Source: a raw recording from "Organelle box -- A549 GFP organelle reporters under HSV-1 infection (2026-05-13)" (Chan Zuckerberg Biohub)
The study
Live A549 human lung adenocarcinoma cells, each well carrying one of eight GFP-tagged organelle markers, are filmed uninfected or after adding mCherry-tagged herpes simplex virus 1 at MOI 3, on a spinning-disk confocal. With this marker there are 9 control fields (A2) and 16 infected fields (B2); fields of one well may overlap and are not independent replicates.

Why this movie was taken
It is one control field for comparison with infected wells, not chosen for what it shows. Four panels of one field: top left, GFP-GOLGA2 (Golgi apparatus), maximum projection that may not span the full cell depth; top right, label-free phase reconstructed from brightfield, one plane; bottom left, the virus's mCherry channel, one plane (no virus added here); bottom right, Hoechst (DNA), one plane. Eight frames, 0 to 21 h on the infected wells' clock, 3 h apart, so cells can move, divide or detach unseen between frames. 0.352 µm per pixel. Fluorescence is reduced in size, with fixed contrast and gamma 0.7; the brightest parts can saturate. No bleaching, drift or focus correction.

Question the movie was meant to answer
Without virus, how do the Golgi marker, cell shape, cell number and nuclei look over 21 h, and does anything change?

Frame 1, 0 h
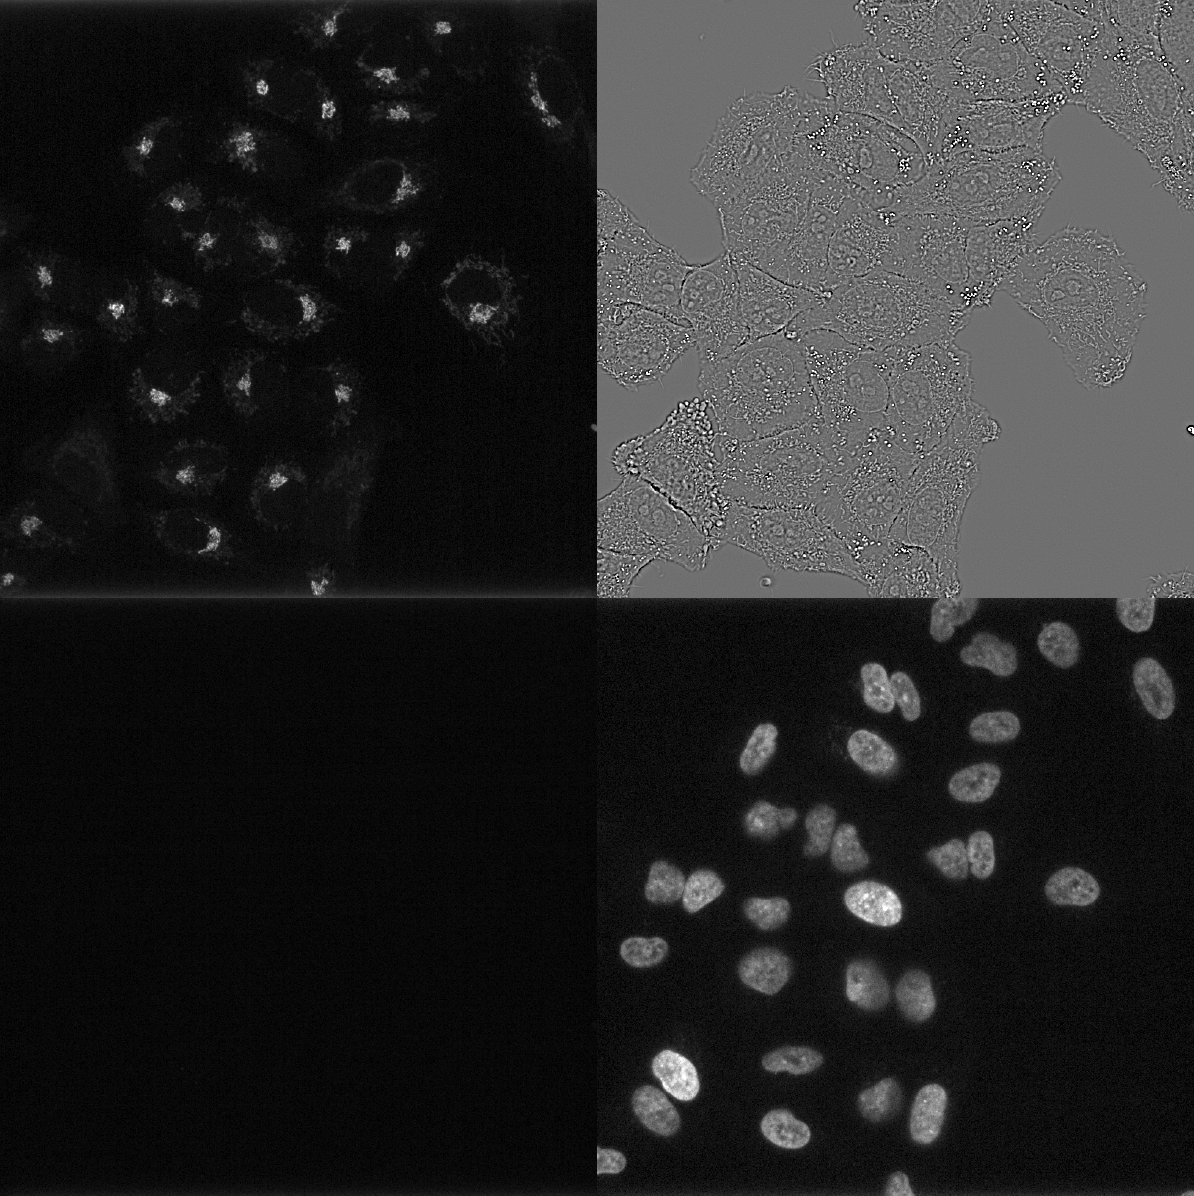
These A549 cells are a lung epithelial tumour line that grows as a cohesive, dividing sheet, and here they form an island with free edges and bare substrate to spread into. Each cell's Golgi is marked by GFP-GOLGA2 (GM130), a cis-Golgi matrix protein that helps tether incoming vesicles and link stacks into a ribbon. In interphase, microtubules and dynein normally gather that ribbon beside the centrosome; at mitosis it disperses and then reassembles. HSV-1 is known to fragment the Golgi late in infection, so this uninfected well shows how much the marker changes through growth, division and crowding alone.

At 0 h the cells look healthy and in interphase. Most hold one compact GOLGA2 cluster against one side of the nucleus, and several extend finer strands around it, so some spread is already normal. Two cells in the lower part of the island carry only weak, diffuse marker, probably from low expression; one is also packed with granules of unknown identity. The roughly 30 nuclei are smooth to lobed, with Hoechst-poor areas that are probably nucleoli, and none shows condensed mitotic chromosomes. Closely paired nuclei may be recent daughters. A broadly spread cell touches the island only at its edge. The mCherry channel is dark, as expected without virus.

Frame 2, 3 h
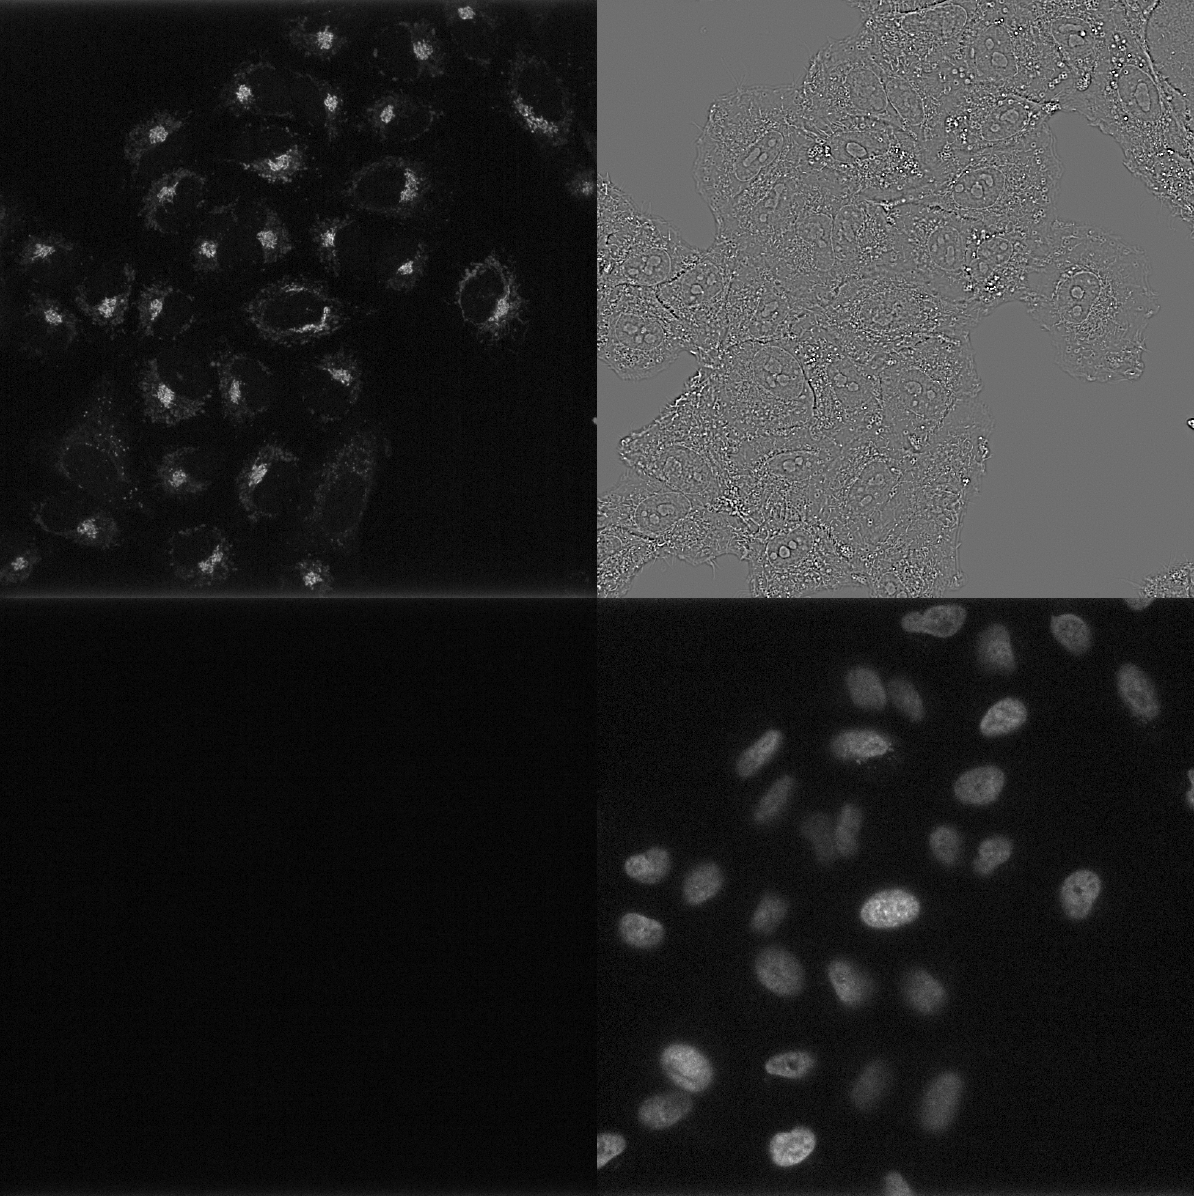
The island is rearranging while staying cohesive: cells shift against one another, and nuclei turn and change outline as the cytoskeleton pulls on them. Two closely apposed nuclear pairs have moved apart, which fits separating daughters or ordinary neighbours moving. No mitotic or fragmented nucleus is visible, and nuclear number is about the same.

Most Golgi remain a juxtanuclear cluster, but their position and spread vary. In the broad cell at the island's edge, the nucleus has turned and GOLGA2 now lies along a different side. In the large central cell, the marker forms a longer band with strands around the nucleus. This probably reflects centrosome and microtubule repositioning, without Golgi breakdown. The granule-packed cell is now flatter, with fewer coarse granules and a visible nucleus, so it was not dying; its weak marker includes scattered puncta.

Hoechst signal is softer and dimmer in many nuclei; a focus shift or bleaching is likelier than DNA loss. The mCherry channel remains dark.

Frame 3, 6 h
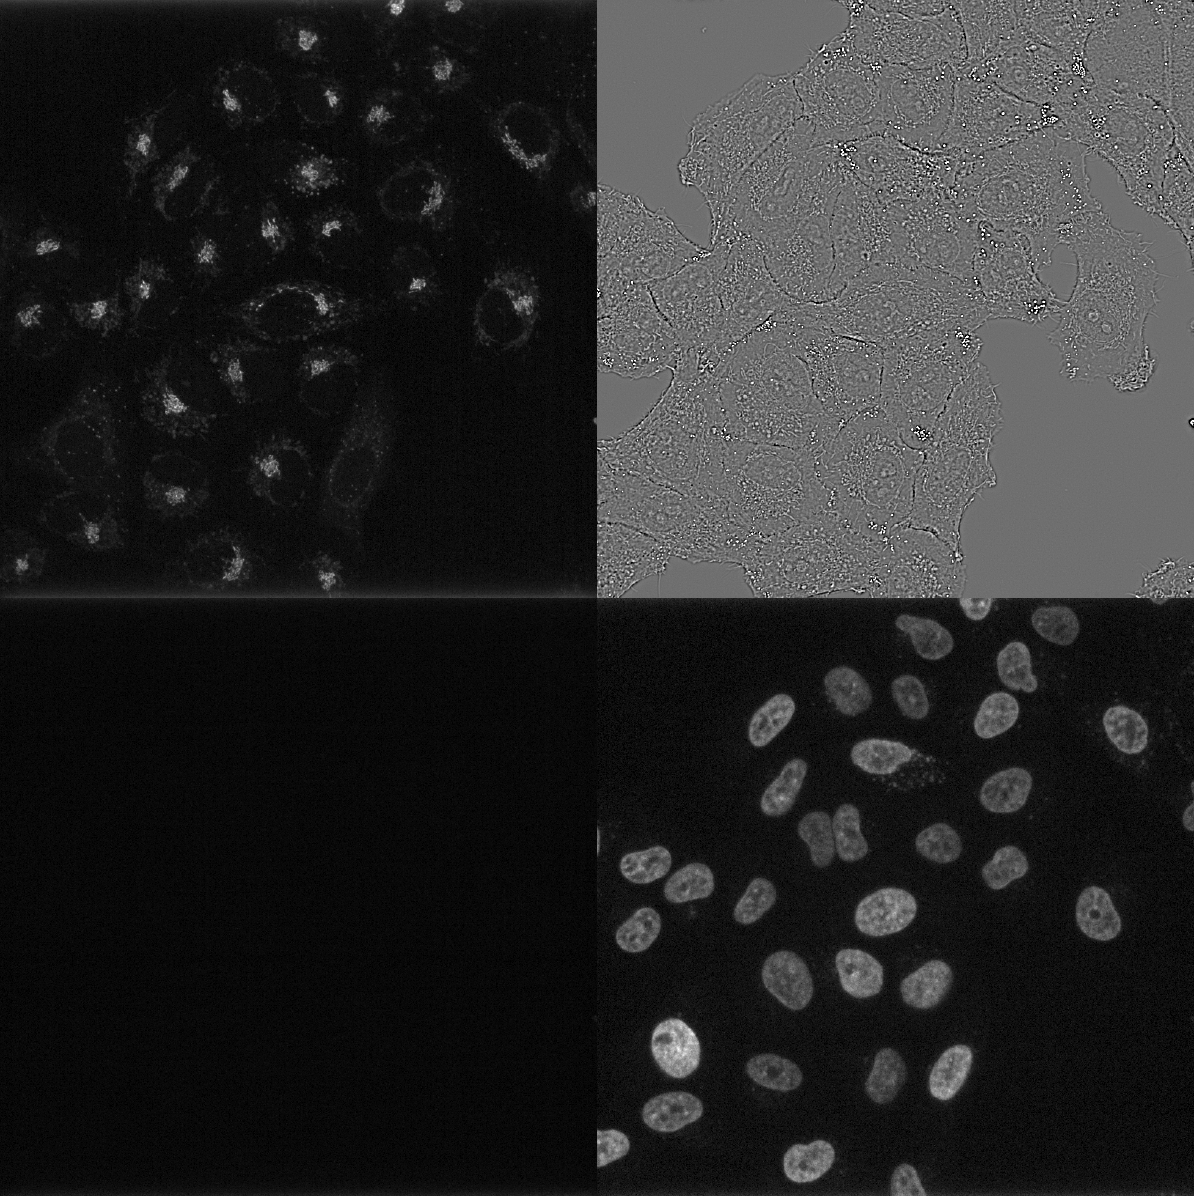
The island keeps spreading and remodelling its contacts, with no sign of division or death. Lamellae extend from several free-edge cells, narrowing the bay near the top, while the broad edge cell draws in and a gap opens between it and its neighbour. This is probably Rac-driven protrusion balanced by actomyosin pull on junctions. No nucleus is condensed or fragmented, and their number is about the same.

Golgi keep their juxtanuclear organisation. In the large central cell, GOLGA2 is still an extended band, but its bulk has moved from one long flank of the nucleus to the opposite one, densest toward one end. The membranes have been repositioned without scattering, as expected if they follow the centrosome. Another Golgi, in the upper island, has gone from a band to a rounder, more punctate cluster. Hoechst puncta, only hinted at earlier, lie beside its nucleus in the same region; these may be dye-laden lysosomes or ingested DNA.

Nuclei again show sharp chromatin and nucleolar voids, supporting a focus shift at 3 h. Two have small lobes, plausible in this tumour line. mCherry remains dark.

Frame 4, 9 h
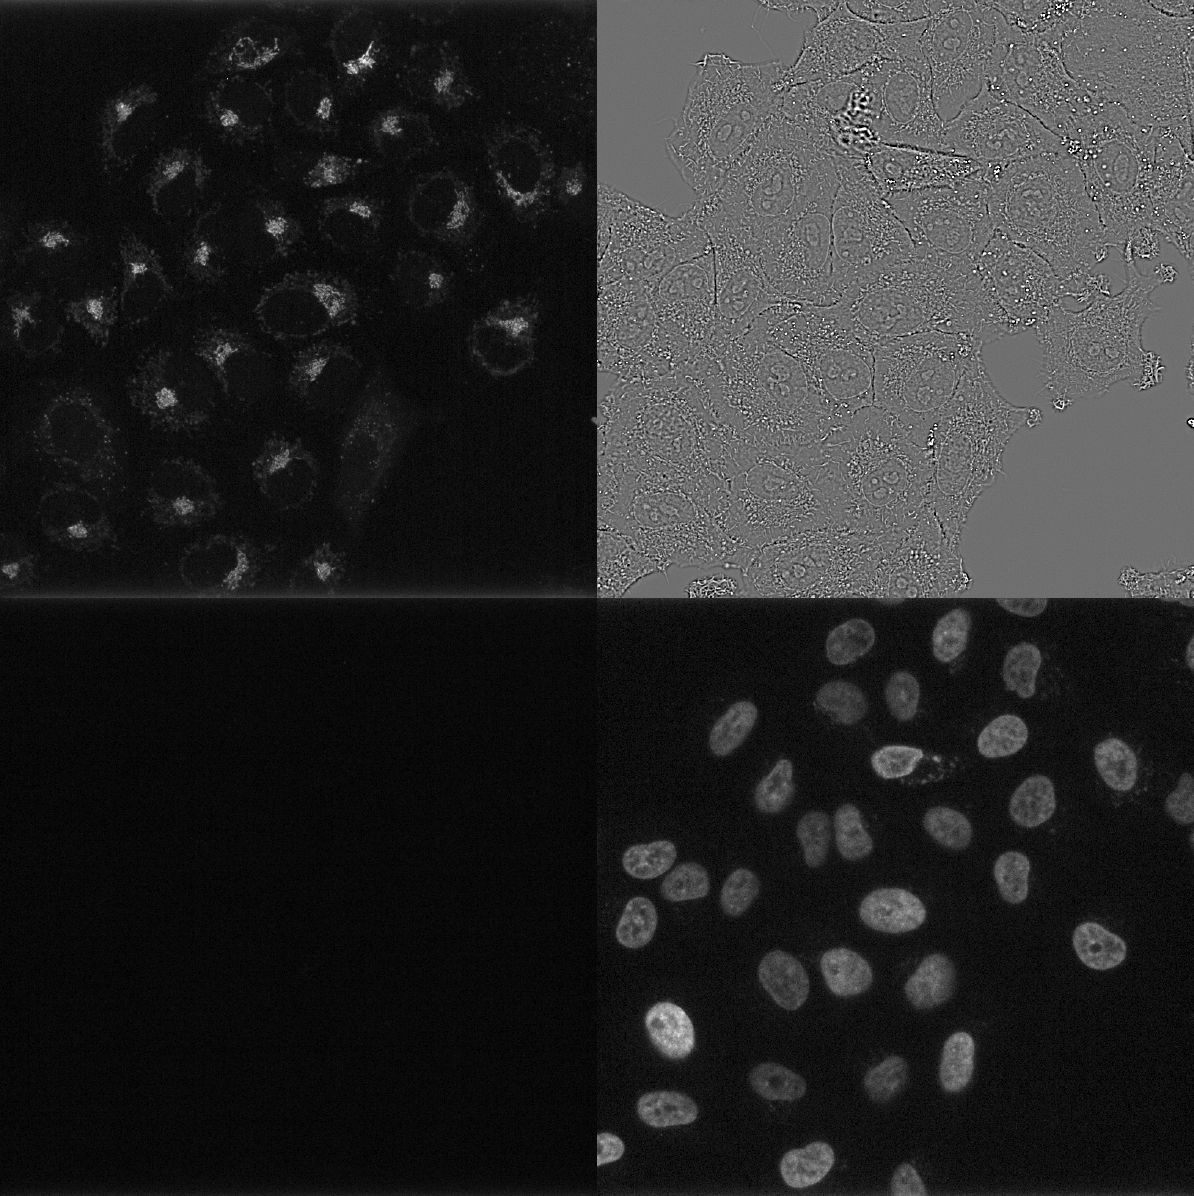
The island keeps spreading without visible division: cells have covered the open space at its lower left and most of the bay near the top, while the upper-left corner stays bare. The broad edge cell has drawn away from the upper neighbours it had joined, keeping thin strands, and touches the island along its left side. Knobbly tufts at the strand tips, at its outer corners and on a nearby cell are probably retracting edges or ruffles. Its nucleus has turned again, with GOLGA2 on the side facing the island. Nuclear number is about the same, with no mitotic figure.

One upper cell, the one with Hoechst puncta, has narrowed, with sharper borders and a smaller, brighter-rimmed, pointed nucleus. This may be contraction or squeezing by neighbours; early stress is possible, but its Golgi remains clustered. Coarse vesicles or blebs beside it carry no obvious DNA or GOLGA2. Fainter puncta now lie beside other nuclei, favouring dye-laden lysosomes over ingested DNA.

Most Golgi stay compact, and the large central cell's band has gathered into a dense mass at one end of the nucleus, so its spread was reversible. A cell near the top, probably the one that held a compact cluster at 6 h, now shows an open, thread-like ribbon. The two weak expressers show scattered puncta, so uninfected Golgi vary widely. mCherry remains dark.

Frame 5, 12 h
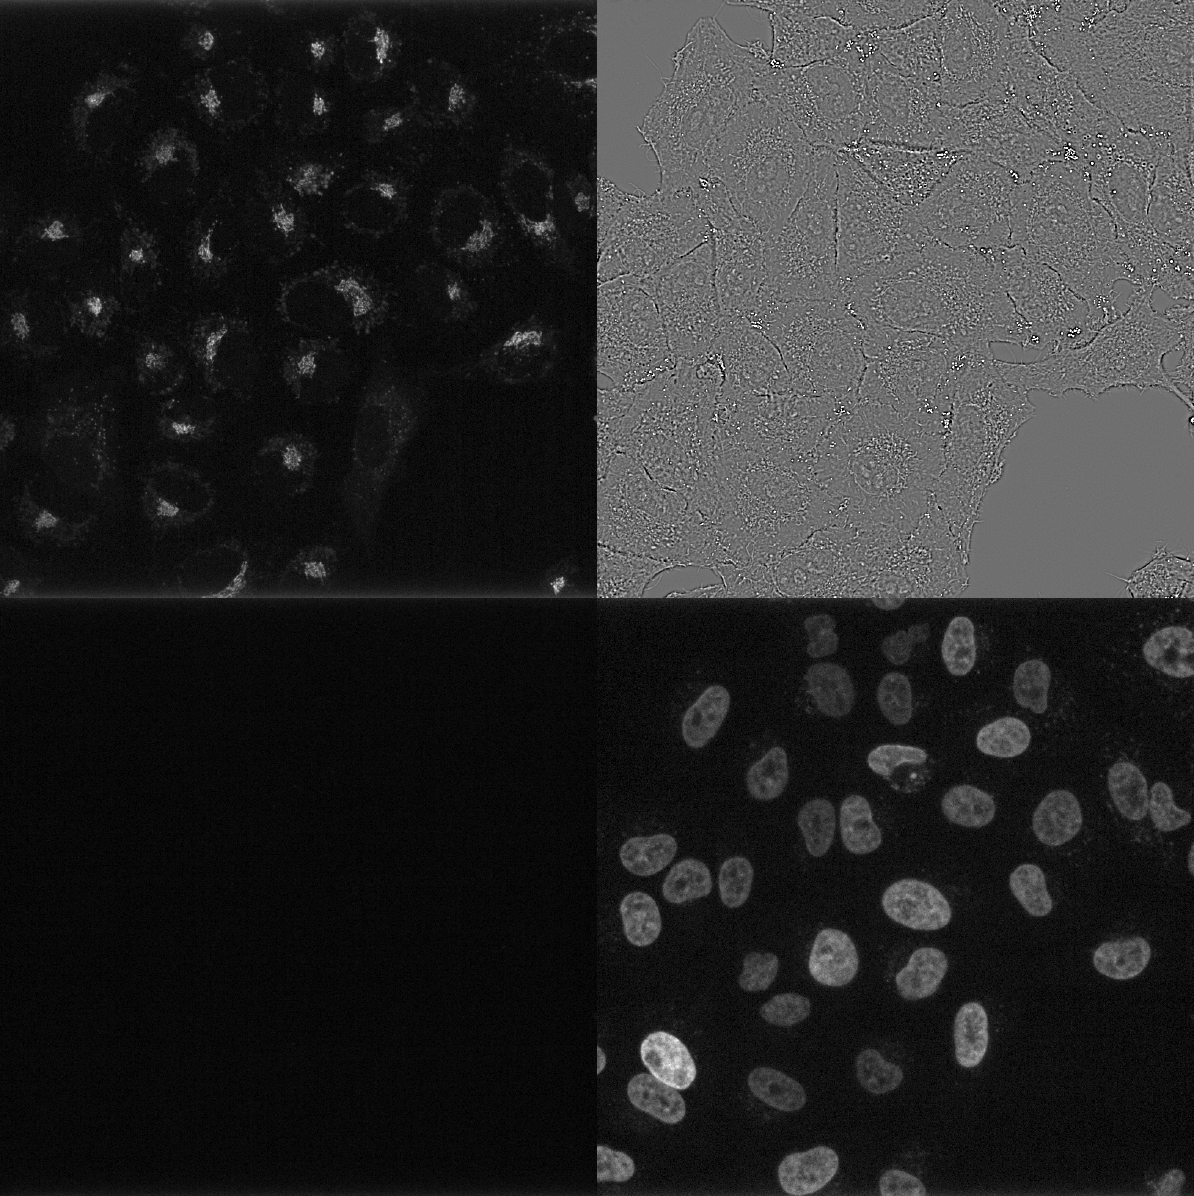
The control cells are proliferating: two divisions were probably completed unseen within these 3 h. Near the top and in the lower-left interior, one nucleus has given way to two smaller, dimmer ones, fitting daughters that split the DNA and re-formed their envelopes. Three of the four are lobed and one, in the lower-left pair, is a smooth oval. Each has its own GOLGA2 cluster, so the Golgi probably dispersed, was shared out and reassembled quickly. The upper pair seems to come from the cell whose compact Golgi had opened into threads by 9 h. In other mammalian cells the ribbon is unlinked in G2 and this is needed for mitotic entry (PMC10941482), so the opening may have been premitotic, though a 3 h gap leaves the link unproven. Other extra nuclei lie at the field's borders and probably moved in.

The pointed nucleus is now crescent-shaped, its hollow holding GOLGA2 and Hoechst puncta, as expected if Golgi and dye-laden lysosomes crowd around the centrosome. The neighbouring coarse vesicles are gone and the cell persists, weakening the case for early death. The broad edge cell has lost its tufts and spread along the gap, reducing it to a slit. mCherry remains dark.

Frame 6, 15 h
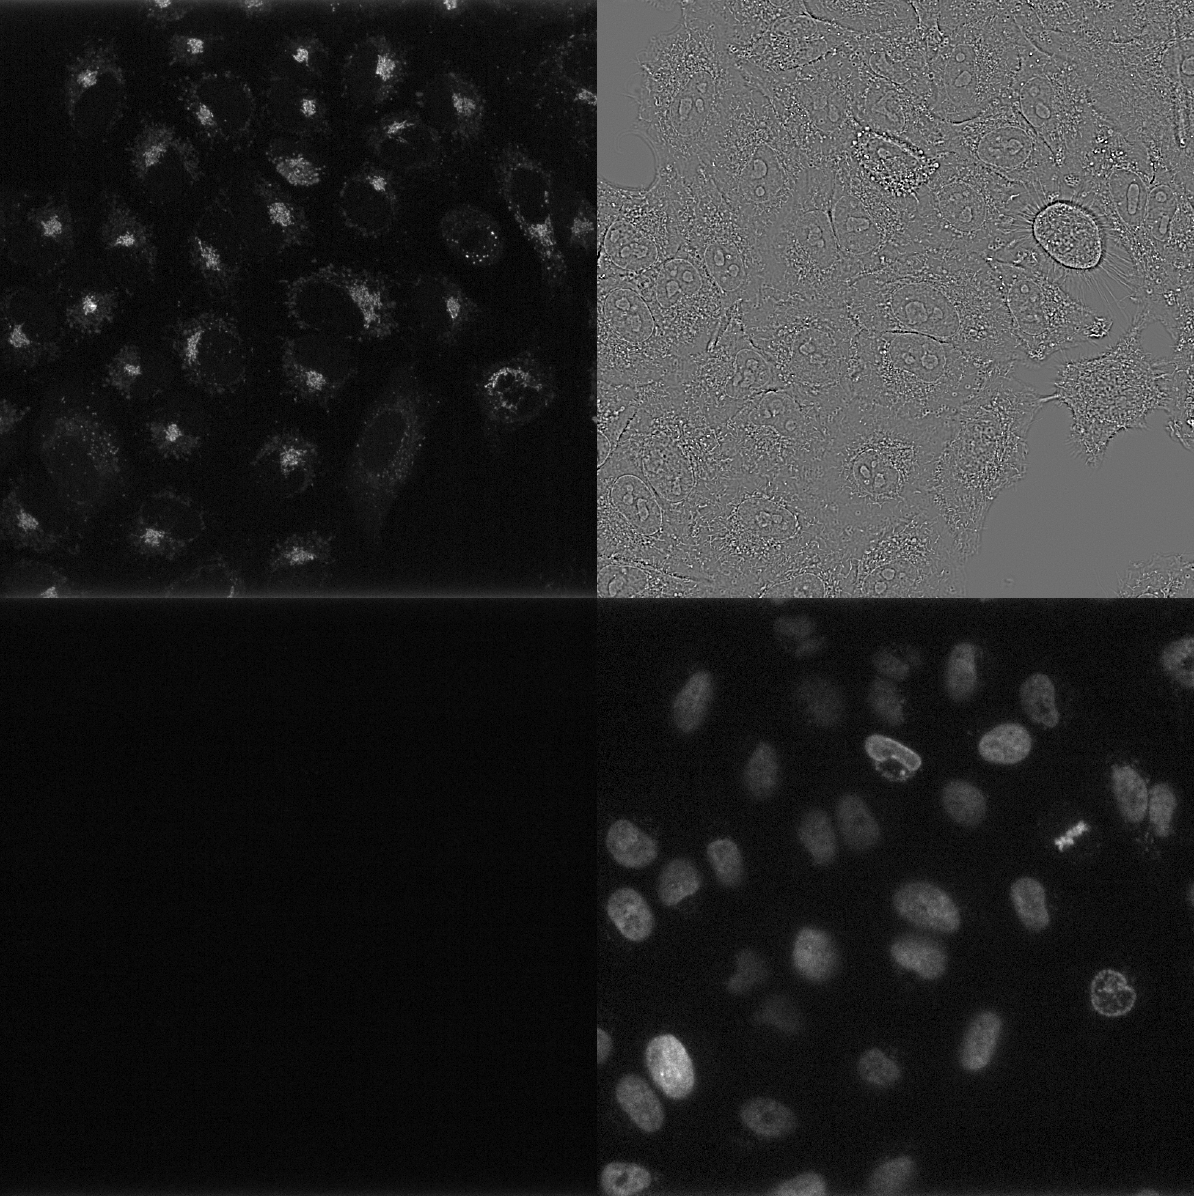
Mitosis is now directly visible. The cell right of centre, an ordinary interphase neighbour at 12 h, has reached metaphase: it has rounded up, leaving retraction fibres anchored to the substrate, and its chromosomes form a plate. Its GOLGA2 has gone from a juxtanuclear ribbon to haze with a few bright puncta. In other mammalian cells, CDK1 and Plk1 drive this by phosphorylating GM130 and GRASP proteins, blocking tethering and unlinking stacks.

The broad edge cell is probably in prophase. It has drawn in, leaving thin strands to its neighbours and reopening the gap, while its nucleus has rounded with chromatin clumped beneath the envelope and its GOLGA2 has broken into pieces around it. Stress or early death could look similar.

The crescent-nucleus cell has contracted further, its nucleus folded around the puncta, which revives the stress reading, though its GOLGA2 stays clustered. Flat cells' nuclei blur while these taller cells stay sharp, suggesting a higher focal plane. mCherry remains dark.

